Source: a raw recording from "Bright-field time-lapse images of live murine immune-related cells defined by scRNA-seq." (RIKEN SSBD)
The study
The depositors filmed single live mouse cells in bright field, then isolated each with an automated cell picker and profiled it by single-cell RNA sequencing, which gave its type. One set covers three cell lines (T cell, leukemia, hematopoietic progenitor), the other primary blood CD4+ T, CD8+ T and B cells.

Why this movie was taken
It is one of many recordings pairing a cell's label-free appearance with its sequencing-defined type. This cell was typed as leukemia line; the three lines were apparently imaged as a mixture (inferred from the file name). Nikon Ti2-E, 20x objective, one focal plane, no projection. Grey levels are optical contrast and depend on focus; there is no reporter. 30 frames, 1 min apart, 0 to 29 min. The field is 32 x 32 µm, enlarged 4x to 0.08 µm per pixel, with one fixed contrast and no frames dropped or averaged. The crop appears to be re-centred on the cell, so travel cannot be measured and surrounding objects may seem to shift. Other cells in view are of unknown type. No treatment or stimulus is recorded; medium, temperature and substrate are unknown. The movie was not selected for any event.

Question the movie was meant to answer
What do the shape, outline and internal texture of this cell look like over 29 min, and do they change?

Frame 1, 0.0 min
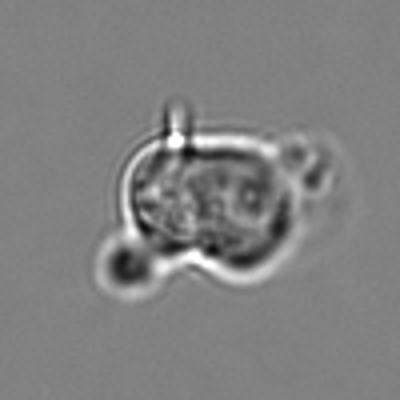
This is a single living mouse leukemia-line cell, a blood cell normally suited to life in suspension. Its shape is set by a contest between the contractile actomyosin cortex under the plasma membrane and the pressure of the cytoplasm. Where the cortex weakens or detaches, the membrane can swell into a bleb; where actin filaments bundle or polymerise outward, it extends spikes or lobes. The recording asks whether this outline and the internal texture hold or change over 29 min, in a cell whose type was later read from its RNA. Without a reporter, contrast comes only from refractive index and focus.

The cell starts out non-spherical, about 14 by 11 µm, with a continuous, sharply refracting edge that suggests an intact membrane. Its cortex is unevenly shaped: one side is indented, a narrow projection stands out from the opposite side, and small lobes sit at one end. A rounded body of about 4 µm abuts the cell beside the indentation; it could be a bleb, a uropod-like knob or attached debris, and motion should help decide. Inside, granular cytoplasm, probably rich in vesicles and mitochondria, fills one half. The smoother half probably holds the nucleus, and its dark, ringed spot may be a nucleolus. The indentation alone is not evidence of division.

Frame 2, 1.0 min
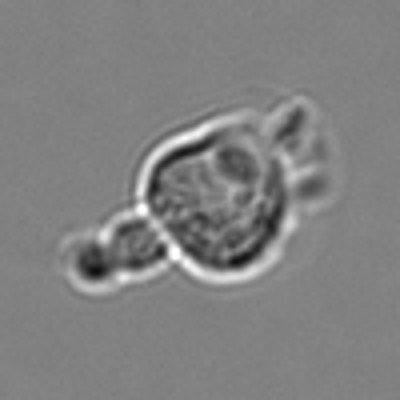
The cell is crawling: against the stationary background it has moved about 19 µm within a minute, toward the end that carried the small lobes. It has remodelled its cortex on the way and now looks polarised along that axis, as amoeboid leukocytes do; speeds above 10 µm/min are known for immune cells (PMC11520405). Its granular end has narrowed into a tail about 7 µm long, which joins a rounder main body at a waist of roughly 4 µm. The waist is pinched on both sides. A contractile actomyosin band probably squeezed cytoplasm into the tail, although the line across the waist could also be a contact between two separate bodies.

The rounded knob now sits at the tail's tip and has been carried along about 17 µm, so it is probably a uropod-like end or material stuck there rather than loose debris. At the opposite, leading end the small lobes have lengthened into two blunt protrusions, while the narrow lateral projection is gone, probably retracted or out of focus. The dark oval near these lobes may be a nucleolus or a vacuole.

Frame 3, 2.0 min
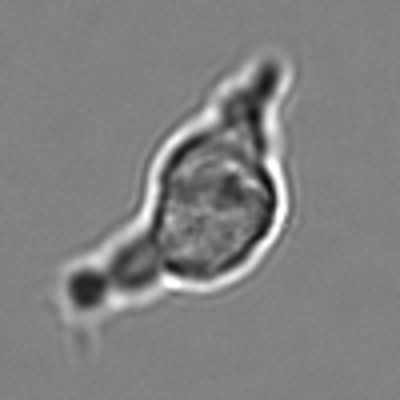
The cell keeps crawling, another 14 µm or so in this minute, and has reorganised its front, replacing the two separate blunt protrusions with one tapering extension about 6 µm long. One lobe probably grew by actin polymerisation or pressure-driven flow while the other retracted, although the two could also have merged between frames. The main body narrows slightly and draws smoothly into this extension, while the tail and its terminal knob trail opposite, so the polarised axis is maintained but bent.

The bright line across the waist has gone and the outline now runs smoothly from body to tail on one side. With the tail keeping pace with the body, this favours one continuous cell with a relaxing constriction over two touching bodies, though a focus shift could also weaken the line. A faint, thin process hangs from the knob; it could be a retraction fibre, but it points to the side of the knob's path rather than back along it. Inside, the distinct oval is replaced by irregular dark patches beneath curved bands, possibly the nuclear edge; rotation or focus could explain this, so its identity remains open.

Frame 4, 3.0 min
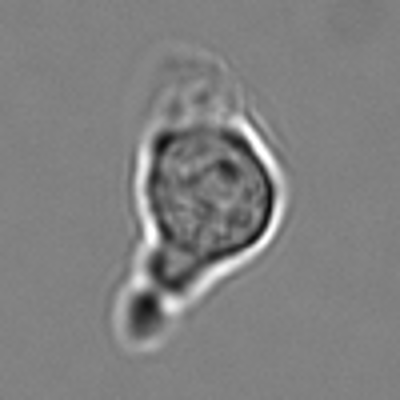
The cell has turned into the direction its narrow extension pointed, by about 40 degrees, and moved roughly 17 µm that way, though this step is the least certain of those so far. At its front the extension has been replaced by a broad, thin sheet, about 7 µm wide and reaching roughly 6 µm beyond the rounded body. Its low contrast and curved, faint edge suggest a lamellipodium, in which branched actin polymerisation probably pushes the membrane outward while excluding most organelles. A few darker spots near its base could be ruffles or remnants of the former extension. Part of the sheet may lie out of focus, so its thinness is not certain.

At the rear, the tail's middle segment has become a wedge continuous with the main body, further supporting a single cell. The knob persists, now slightly elongated behind a narrow neck, probably under rear cortical contraction. Its trailing process is no longer visible, perhaps detached, retracted or out of focus. Tail and front now lie more nearly in line, as in a crawling leukocyte. Granular texture fills the rounded body, while one compact dark spot recurs near the earlier patch, so a nucleolus or vacuole remains possible.

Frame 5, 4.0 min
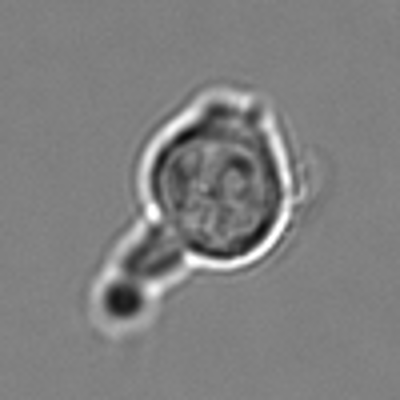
The cell has crawled about 15 µm straight on, in the direction its broad sheet faced, and its front now looks different. That advance is more than twice the sheet's 6 µm reach, so the body has probably moved over the sheet's old ground; the lamellipodium need not simply have retracted, and these frames sample successive fronts rather than one structure. The present front is a cap about 2-3 µm deep with small bumps. A faint, thin ruffle also lies along one flank, perhaps a new protrusion, so the cell may be testing another direction.

At the rear, the wedge has become a nearly parallel-sided stalk, with the rounded knob still at its tip and a faint process pointing back along its path, which would fit a retraction fibre. The neck is pinched on both sides again, so the relaxation suggested earlier did not last. Cortical tension probably rounds the main body while the stiffer nucleus stays out of the stalk.

A thin inner ring, about 8 µm across, probably marks the nuclear envelope. If so, much of the texture earlier called granular cytoplasm may be chromatin. The compact dark spot now forms an arc around a paler centre, through rotation or focus, so its identity remains open.

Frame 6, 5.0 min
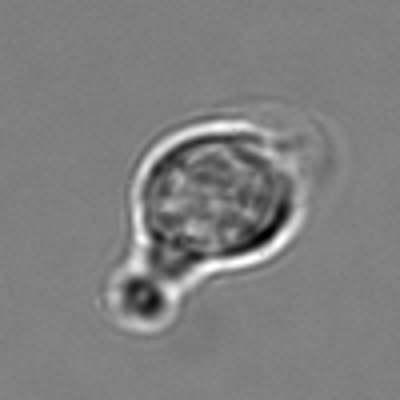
The cell is still crawling, about 13 µm in this minute, and is shifting its front toward the flank where the faint ruffle had appeared. There a broad, thin sheet now reaches about 4 µm beyond the body, while the bumpy cap beside it has been absorbed into a smooth edge. Branched actin is probably building a new lamellipodium here while the old front is dismantled or run over. The path has bent by only about 10 degrees so far, so the sheet shows where the cell may steer rather than where it has been. The front lies almost opposite the tail, restoring the crawling-type axis seen at 3 min.

The rear has shortened at the same time: the stalk has gone from roughly 5 µm to 3 µm and widened into a wedge at the body. Actomyosin contraction probably pushed its cytoplasm forward, although tilt could foreshorten it. The knob stays attached and keeps pace; it now has a paler centre, which could be focus or internal structure.

The large textured interior, still partly ringed, has become slightly oval along this axis, fitting a deformable nucleus. The dark arc is no longer recognisable, so it was probably not a fixed, solid structure held in focus.

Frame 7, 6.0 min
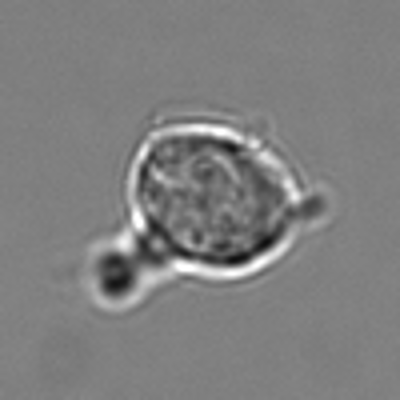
The cell has followed the sheet it was building: it turned by about 40 degrees and moved some 10 µm, nearly the way that sheet faced, more slowly than before. That advance exceeds the sheet's 4 µm reach, so the old lamellipodium may have been run over as well as disassembled; what remains is a bumpy, broken rim on the body's edge. Two smaller protrusions flank that rim: a thin ruffle about 1 µm deep along one side, and a stubby, knobbed projection of about 2.5 µm on the other. The projection could be a bleb or a remnant gathered from the sheet. The body tapers toward it, suggesting local pull or outflow.

The rear is steadier. The knob and short stalk have followed, though they have swung relative to the body, and a faint process points back from the knob along its path, perhaps a retraction fibre. A small, paler granule or vesicle sits in the stalk. The rear thus outlasts each front, while the front is repeatedly rebuilt.

Fine arcs and a small ringed dark spot replace the coarser interior mottling. A nucleolus or chromatin fold is possible, but rotation or focus could also explain this.

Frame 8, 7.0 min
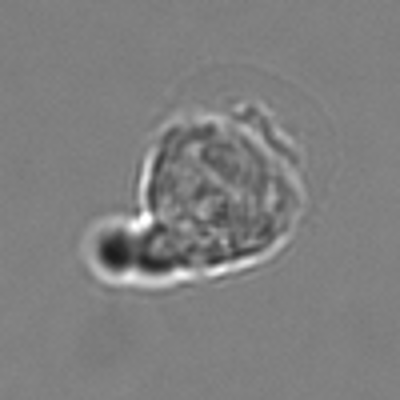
The cell has stopped advancing, although it has rebuilt its front as its widest sheet yet. The body and knob together have slipped back about 3.5 µm, while a thin fan now spans roughly 15 µm and reaches about 4-5 µm beyond the body. Branched actin is probably spreading this lamellipodium over the substrate, but without carrying the cell forward. Irregular ridges about 6 µm long lie within it near the body, and are probably ruffles folding back. The stubby projection is gone, probably absorbed or retracted, so it was transient. The body's edge has lost contrast mainly where it meets the fan, suggesting that the cell is thinning there, although some focus change cannot be excluded.

At the rear, the stalk has widened into the body along one side, leaving a sharp notch only on the other. The knob now sits close behind it, consistent with rear contraction feeding cytoplasm forward or with the body relaxing back onto a held tail. Granules crowd near the stalk base, probably vesicles or mitochondria behind the nucleus, as in crawling leukocytes. A straight bright line borders a darker oval in the interior. It could be a nuclear fold or lobe boundary, but one focal plane cannot settle this.

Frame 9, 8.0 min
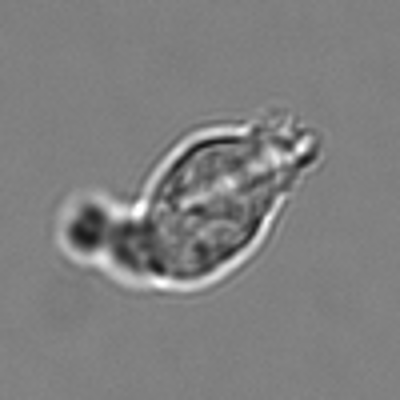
The cell has withdrawn its fan within a minute and pulled itself into a spindle. The body did not advance over the fan but shifted about 4 µm sideways, so this sheet probably did retract. In its place a compact, crumpled tuft of small folds and knobs, about 5-6 µm across, caps the end opposite the tail. The lamellipodium's actin probably disassembled or folded back, concentrating membrane into ruffles or small blebs. The body, nearly round before, is now about 13 by 10 µm and tapers toward the tuft, perhaps from flank contraction or a remaining attachment at the front. Its flanks have regained a strong edge, fitting a thicker, steeper body, although focus may contribute.

At the rear, the stalk again stands clear of the body, with dark granules, probably organelles, inside it. The neck behind the knob is pinched on both sides, so last minute's shortening has partly reversed. The knob itself moved only about 2 µm, less than the body, so the tail may be holding to the substrate. It now shows two dark spots.

A bright streak runs along the long axis. It could be a nuclear fold, a cleft between lobes or a surface ridge.

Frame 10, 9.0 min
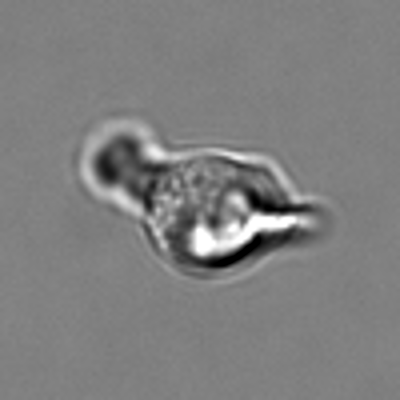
The cell is swinging about its tail: the body has moved about 6 µm sideways while the knob moved little more than 1 µm, so the tail is probably held to the substrate. In T cells a uropod that fails to release can stay attached while the front goes on moving, for instance when Rho kinase is inhibited (PMC2808253); nothing here shows the cause. The crumpled front has gathered into one narrow, tapering projection, which reaches about 3 µm beyond the body, roughly opposite the tail.

The projection continues back over the body as a very strongly refracting ridge, about 10 µm in all. Collapsed ruffles have probably folded into a thick pleat, or the front has rolled up and lifted off the substrate; such a ridge, partly out of the focal plane, would focus light like a lens. An external fibre lying against the cell is less likely but not excluded. The paler pocket enclosed by the bend could be a membrane fold or a vacuole.

The neck behind the knob has widened, so knob and stalk now form one blunt lobe. This supports the knob being part of the cell rather than stuck debris. Fine granules, probably vesicles or mitochondria, crowd the body at the tail's base. The bright streak seen at 8 min may have been an early stage of this ridge, which would favour a surface fold over a nuclear cleft.

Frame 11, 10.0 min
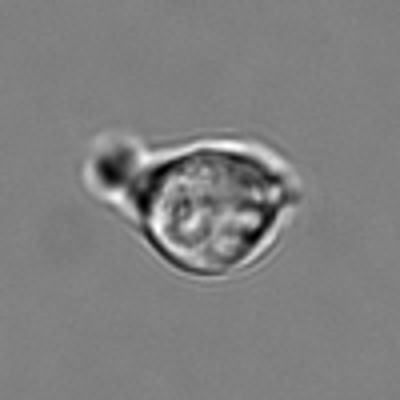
The cell has drawn in its narrow front and dismantled the strong ridge, rounding up into a compact body about 11 by 10 µm. Only a blunt tip of roughly 1 µm remains, with two or three small bright granules or folds just behind it. The ridge and projection vanished together, which suits a transient membrane pleat flattening as it was pulled back, although a fibre slipping off or a focus shift could look similar. Cortical tension probably now dominates, as the flanks are smooth and arched with no sheet visible.

At the rear, the stalk has become a short, tapering wedge, and the knob is rounder and more distinct again, so its merging at 9 min was brief. A dark crescent of cytoplasm fills the wedge behind a bright inner arc, probably the back of the nucleus pressing toward the tail. Rounded, curved patches inside could be chromatin and nucleoli, nuclear folds or overlying membrane folds; a single plane cannot separate these.

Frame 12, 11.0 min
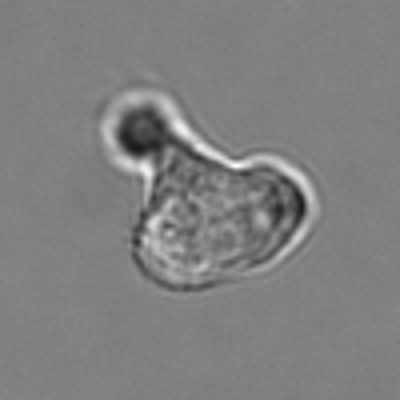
The cell has given up its compact shape and broadened sideways into two lobes, so the rounding at 10 min was only a brief pause. The body has also swung about 4 µm further round the knob, which stayed within about 1.6 µm of its place, so the tail still seems to be held. The body is now about 14 µm across, with one smooth, blunt lobe where the small tip had been and another bulging beside the tail. Cytoplasm probably flowed into both as the cortex locally relaxed, while the flank between tail and front lobe became concave, perhaps under contraction or pull from the held tail. The paler, weak-edged side lobe suggests flattening there, though focus may contribute. Neither lobe shows a broad, thin sheet.

At the rear, the wedge has widened and filled with granular cytoplasm, and the knob remains distinct. Its strong halo fits a thick, rounded end, possibly raised. Tiny dark beads where the wedge meets the side lobe are probably membrane folds.

The bold interior patches have given way to fine granularity, which favours surface folds or focus over fixed nuclear structures. The bright arc no longer faces the tail squarely, so my reading of it as the nuclear rear is weakened.

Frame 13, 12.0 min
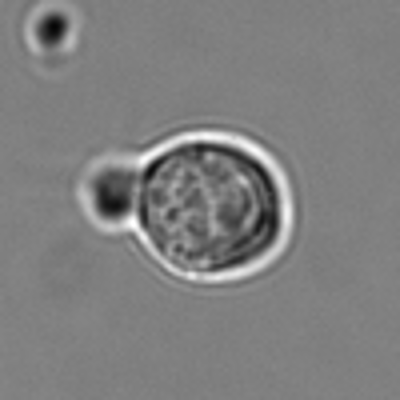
The cell has pulled both lobes back, swung about 6 µm back round its knob and rounded up more completely than at 10 min, into a smooth body about 11 µm across with no sheet, ruffle or concave flank. A strong, even halo now rings it, including the side where the flattened lobe had a weak edge, so the cell has probably become thicker and less spread. Cortical actomyosin tension probably dominates all round, perhaps after adhesion under the body was lost; focus may add to the contrast.

The knob has again moved only about 2 µm, and faint, thin processes run outward from it, so the tail may still be held. The granular wedge has been absorbed into the body, and the knob sits directly against it, blurred and probably out of the focal plane. The body's edge now crosses the junction, so a tight neck, overlap or an adhering separate body all remain possible.

Dark granules, probably organelles, lie mostly on the knob side. Opposite, curved inner lines enclose a smoother dark patch, perhaps nuclear envelope and nucleolus. A small, separate round body now lies nearby where there was none at 10 min, so it has arrived since; nothing shows that this cell shed it.

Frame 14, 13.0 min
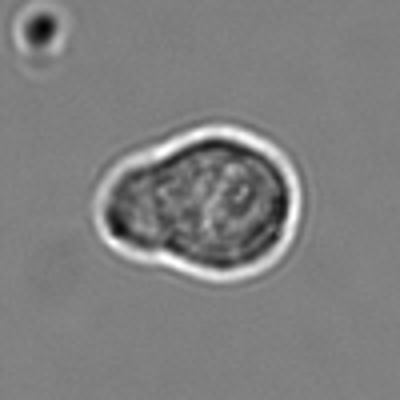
The cell has opened its tail back into the body. The knob is no longer a dark, blurred ball behind a tight junction. It has become a broad lobe about 7 µm wide, in focus and filled with the same granular texture as the body. The edge that crossed the junction is gone, and only a shallow waist of roughly 6 µm remains, so cytoplasm probably flowed in as the constricting cortex relaxed. This argues strongly against the separate adhering body I left open at 12 min, and fits a knob that is a rear part of the cell. Part of the change may be the knob settling into the focal plane. A compact dark patch at the lobe's corner may be what is left of it.

The rest of the cortex stays smooth and strongly haloed, with no sheet or ruffle, so the cell appears to remain thick and little spread. It is now about 14 by 10 µm, elongated along the tail axis.

The smooth dark patch opposite the tail now encloses a bright spot. A nucleolus or nuclear fold is possible, but rotation or focus could also explain this.

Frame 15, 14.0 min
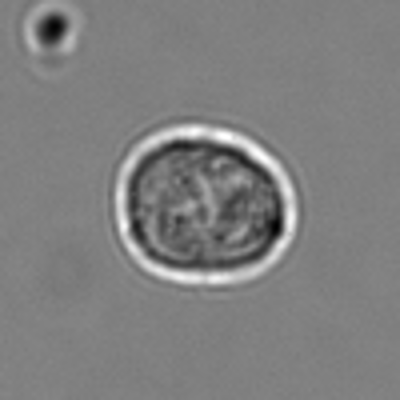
The cell has finished absorbing its tail, and for the first time it shows no front-rear axis in outline. It has also all but stopped travelling, moving less than 1 µm in this minute against the 10-19 µm/min of its first six minutes. The rear lobe and waist are gone, leaving a smooth oval of about 12 by 10 µm with only a slight flattening on one flank. Cytoplasm probably drained back as cortical tension evened out around the cell. The strong, unbroken halo and absence of sheets fit a thick, weakly spread cell. The rear, which I described at 6 min as outlasting each front, is therefore reversible too, although tilting of the lobe out of view could contribute.

Inside, a pale curved streak crosses the middle, as a similar one did at 13 min, and two faint arcs follow one flank, meeting near a small notch. These may outline a folded or two-lobed nucleus, but membrane folds could look similar. Rounding alone does not indicate mitosis, and no chromosome plate is evident. The compact dark patch at the former tail has gone; one now lies at the cortex opposite, and whether it is the same structure is unclear.

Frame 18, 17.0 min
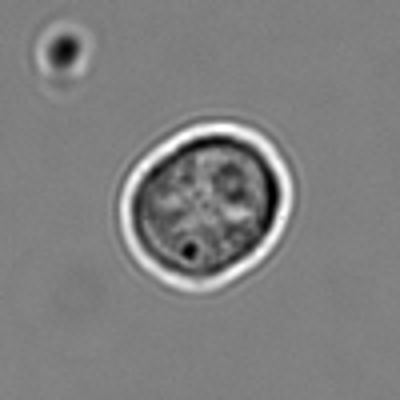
The cell has stayed in its rounded, unpolarised state for three minutes, its longest pause so far, so this is no longer one of the brief roundings between protrusions. It was roundest at 15 min. Since then two opposite flanks have flattened slightly, leaving a skewed oval about 11-12 µm long, but no sheet, tail or neck has re-formed. Cortical tension probably still outweighs protrusion, perhaps with little adhesion; the flat flanks may reflect uneven contraction.

Inside, contents are still shifting. A small dark spot with a pale surround appeared near the cortex at 16 min, and by 17 min is darker, more compact (about 1 µm) and further along the rim. It could be a vacuole, lipid droplet or dense granule; cytoplasmic movement, cell rotation or focus could have brought it into view. Dark patches toward the opposite side have persisted since 14 min and now resolve into a ring about 3 µm across, possibly nucleolar or chromatin structure. The thicker dark rim may mean a thicker cell or changed focus.

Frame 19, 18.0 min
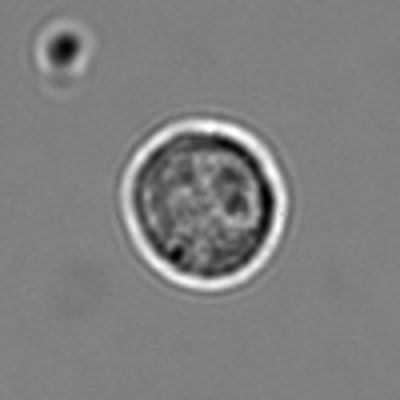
The cell has evened out its cortex again. The two flattened flanks have bowed outward, leaving an almost circular outline about 11.5 µm across with no protrusion. The flattening at 17 min was therefore reversible, probably a small, local imbalance in cortical tension rather than the start of a new axis. The dark rim is now thicker on one side than the other, which could mean slight tilt or uneven thickness.

The cytoplasm is still moving inside this quiet outline. The compact dark spot has shifted about 1 µm and now lies against the cortex, slightly elongated, while the larger dark patches across the cell have barely moved. That difference argues against in-plane rotation and favours a mobile vesicle, droplet or granule, although a roll out of the plane remains possible.

The 3 µm ring has opened into two patches, one notched, so it was probably not a single fixed structure. Two nucleoli or chromatin clumps would fit, but focus could also reshape them.

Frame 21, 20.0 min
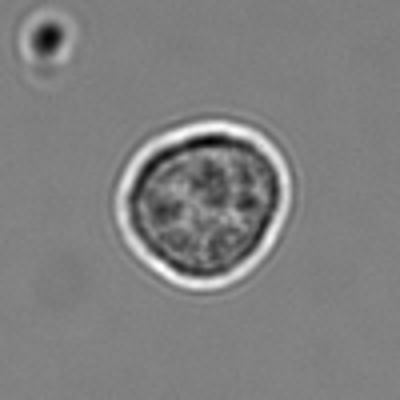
The cell stays rounded and sheet-free, but uneven cortical tension is reshaping it again. It was still nearly circular at 19 min; by 20 min it is a rounded triangle about 12 µm across, with three flattened flanks meeting at blunt corners. Actomyosin probably pulls harder along the flanks, or the cortex yields at the corners. As the flattening at 17 min reversed within a minute, this need not mean a new front is forming.

The interior has rearranged more than the outline. The two adjacent dark patches merged into one mottled area at 19 min, and several separate patches of about 2 µm now spread across the cell. They could be nucleoli or clumped chromatin brought into view as the nucleus or whole cell rolled. The compact spot by the cortex shrank to a faint, ringed dot, then vanished, probably by leaving the focal plane. This broad reshuffling makes the roll I gave less weight at 18 min more plausible, alongside vesicle movement.

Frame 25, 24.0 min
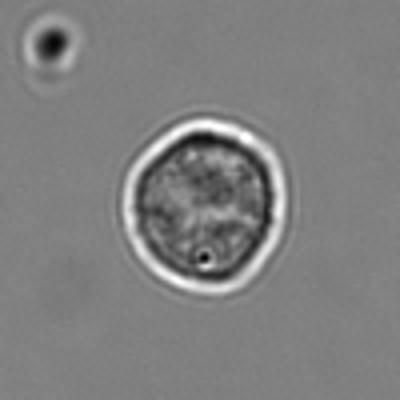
The cell holds its rounded state, now about ten minutes long, while cortical tension keeps redistributing and at least one internal particle moves through its depth. The triangle of 20 min gave way to an angular outline at 22 min, an almost round one at 23 min and blunt corners again by 24 min. No corner grew into a sheet or tail, so these are probably brief imbalances in actomyosin pull.

A compact dark spot under 1 µm appeared in the cell at 21 min, gave way to a small pale grain at 22 min, returned as a faint ring at 23 min, and is sharp again about 1.5 µm from its first position, nearer the cortex. The separate round body barely changed, so general focus drift is unlikely. A vesicle, lipid droplet or other refractile granule probably moves vertically, by diffusion, transport or cell roll. It resembles the spot that vanished by 20 min, but its identity is unproven.

The larger dark patches have blurred and regrouped, so they still cannot be assigned to fixed nuclear structures.

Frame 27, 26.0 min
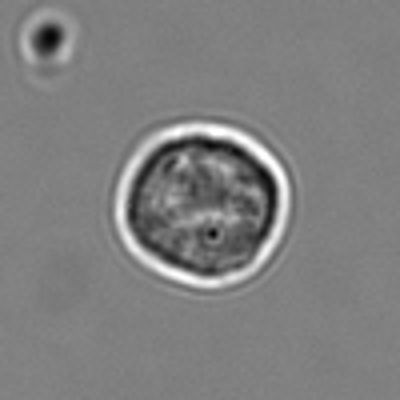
The cell remains rounded and unpolarised, but its cortex has redistributed tension again and its dense particle has moved inward. The long axis has swung by roughly a right angle, leaving a blunt-cornered outline about 12 by 11 µm. Two flanks are flatter, one with a very slight dent, but no sheet or tail has formed. Uneven actomyosin pull probably still reshapes a thick, weakly spread cell without establishing a front.

The compact dark spot travelled about 3 µm from near the cortex by 25 min, when it was blurred, then was sharp again by 26 min after a further 1.4 µm shift. If it is the same particle, it is moving both sideways and in depth. A pale band and the dark patch beside it stayed nearly in place meanwhile, which favours independent movement of a vesicle, droplet or granule over whole-cell roll. Their persistence also makes this part of the interior steadier than I implied at 24 min; a nuclear boundary is possible but unproven.

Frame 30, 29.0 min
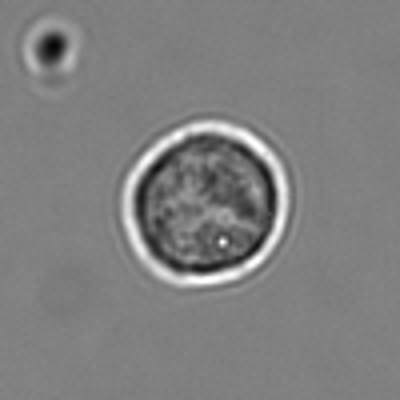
The cell ends the recording still rounded and unpolarised, about 15 minutes after it absorbed its tail, and within about 2 µm of where it then lay. Its cortex has evened out again: the angular outline narrowed at one end by 27 min, then became an almost circular body about 11 µm across. No sheet or tail formed, so tension probably keeps redistributing without establishing a front.

The compact spot stayed dark at 27 min, about 1 µm nearer the cortex, faded to a faint grain at 28 min, and a bright spot lies close by at 29 min. A single small refractile particle crossing the focal plane would reverse contrast this way, and the separate round body kept its appearance. This supports vertical movement of a vesicle or droplet, whose darkness depends on focus. The pale band and its neighbouring dark patch persist but have tilted, perhaps through slight nuclear or whole-cell rotation.

Over 29 min the cell went from fast crawling, through a spell of swinging about its tail, to sustained rounding in place, with an apparently intact edge and no visible division. The cause, possibly a held tail or lost adhesion, remains unknown.

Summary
This leukemia-line cell's shape reflects a balance between actin-driven protrusion, contraction of its actomyosin cortex and adhesion; none of these was labelled, so their roles are inferred. Although the crop follows the cell, the fixed background shows its travel. From 0 to 6 min it crawled about 80 µm, at roughly 13-19 µm/min for five minutes and 10 µm/min in the sixth, led by lobes or thin sheets, probably lamellipodia, with a knob-tipped tail trailing. Each front was replaced within a minute, at least partly because the body moved over its ground. After 6 min it stopped advancing: a wide fan at 7 min retracted, and to 12 min the body swung about a knob that moved only 1-3 µm per minute, as if the tail were held. It rounded briefly at 10 min, spread into two lobes at 11 min and rounded again at 12 min. The tail opened into the body at 13 min and was absorbed by 14 min. From then until 29 min the cell stayed compact, about 11-12 µm across, and within about 2 µm of one place, with only small flattenings and blunt corners. Inside, patches regrouped and a small particle moved.

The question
The movie answers clearly for outline and partly for texture. The outline changes from polarised and irregular (0, 5 and 10 min), with sheets, folds and a tail, to a smooth, strongly haloed, nearly round body (14 to 29 min; compare 17 and 29 min). The edge looks intact throughout, and no division is visible. Internal texture is granular and mottled, with curved lines, dark patches and a compact spot, and it changes between most frames. In one focal plane without a label, nucleus, nucleoli and membrane folds cannot be separated, and cell roll or focus may explain some changes. One cell cannot show which features are typical: two other cells of this line from the dataset moved less than 1 µm/min in the intervals sampled.

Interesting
1. The cell stopped travelling at 6-7 min, about six minutes before it rounded (12-14 min), so arrest came before loss of polarity. A tail that failed to release, lost adhesion, a signalling change or stress from imaging could explain this. The order is clear; its cause is unknown. Imaging adhesion and F-actin, varying substrate and light dose, and filming longer would test this.

2. The tail outlasted several fronts, acted as a pivot, then merged with the body. It could be a uropod-like rear. In other leukocytes, Rho kinase and myosin II release the uropod, and blocking Rho kinase can leave a long tail attached while the front moves on (PMC2808253, PMC9630475). I am fairly confident the tail belongs to the cell, but not of its identity. Labelled myosin and uropod proteins such as ezrin or CD44, with ROCK inhibition, would test this.

3. A compact spot in the rounded cell was dark at 17 min, came and went from 20 to 28 min, and a bright spot lay nearby at 29 min. A vesicle or lipid droplet moving in depth would fit, but whether it is one particle is uncertain; another cell of this line holds a similar spot that turns from bright to dark. Fast z-stacks with lipid and lysosome dyes, then microtubule disruption, would separate transport from diffusion or cell roll.

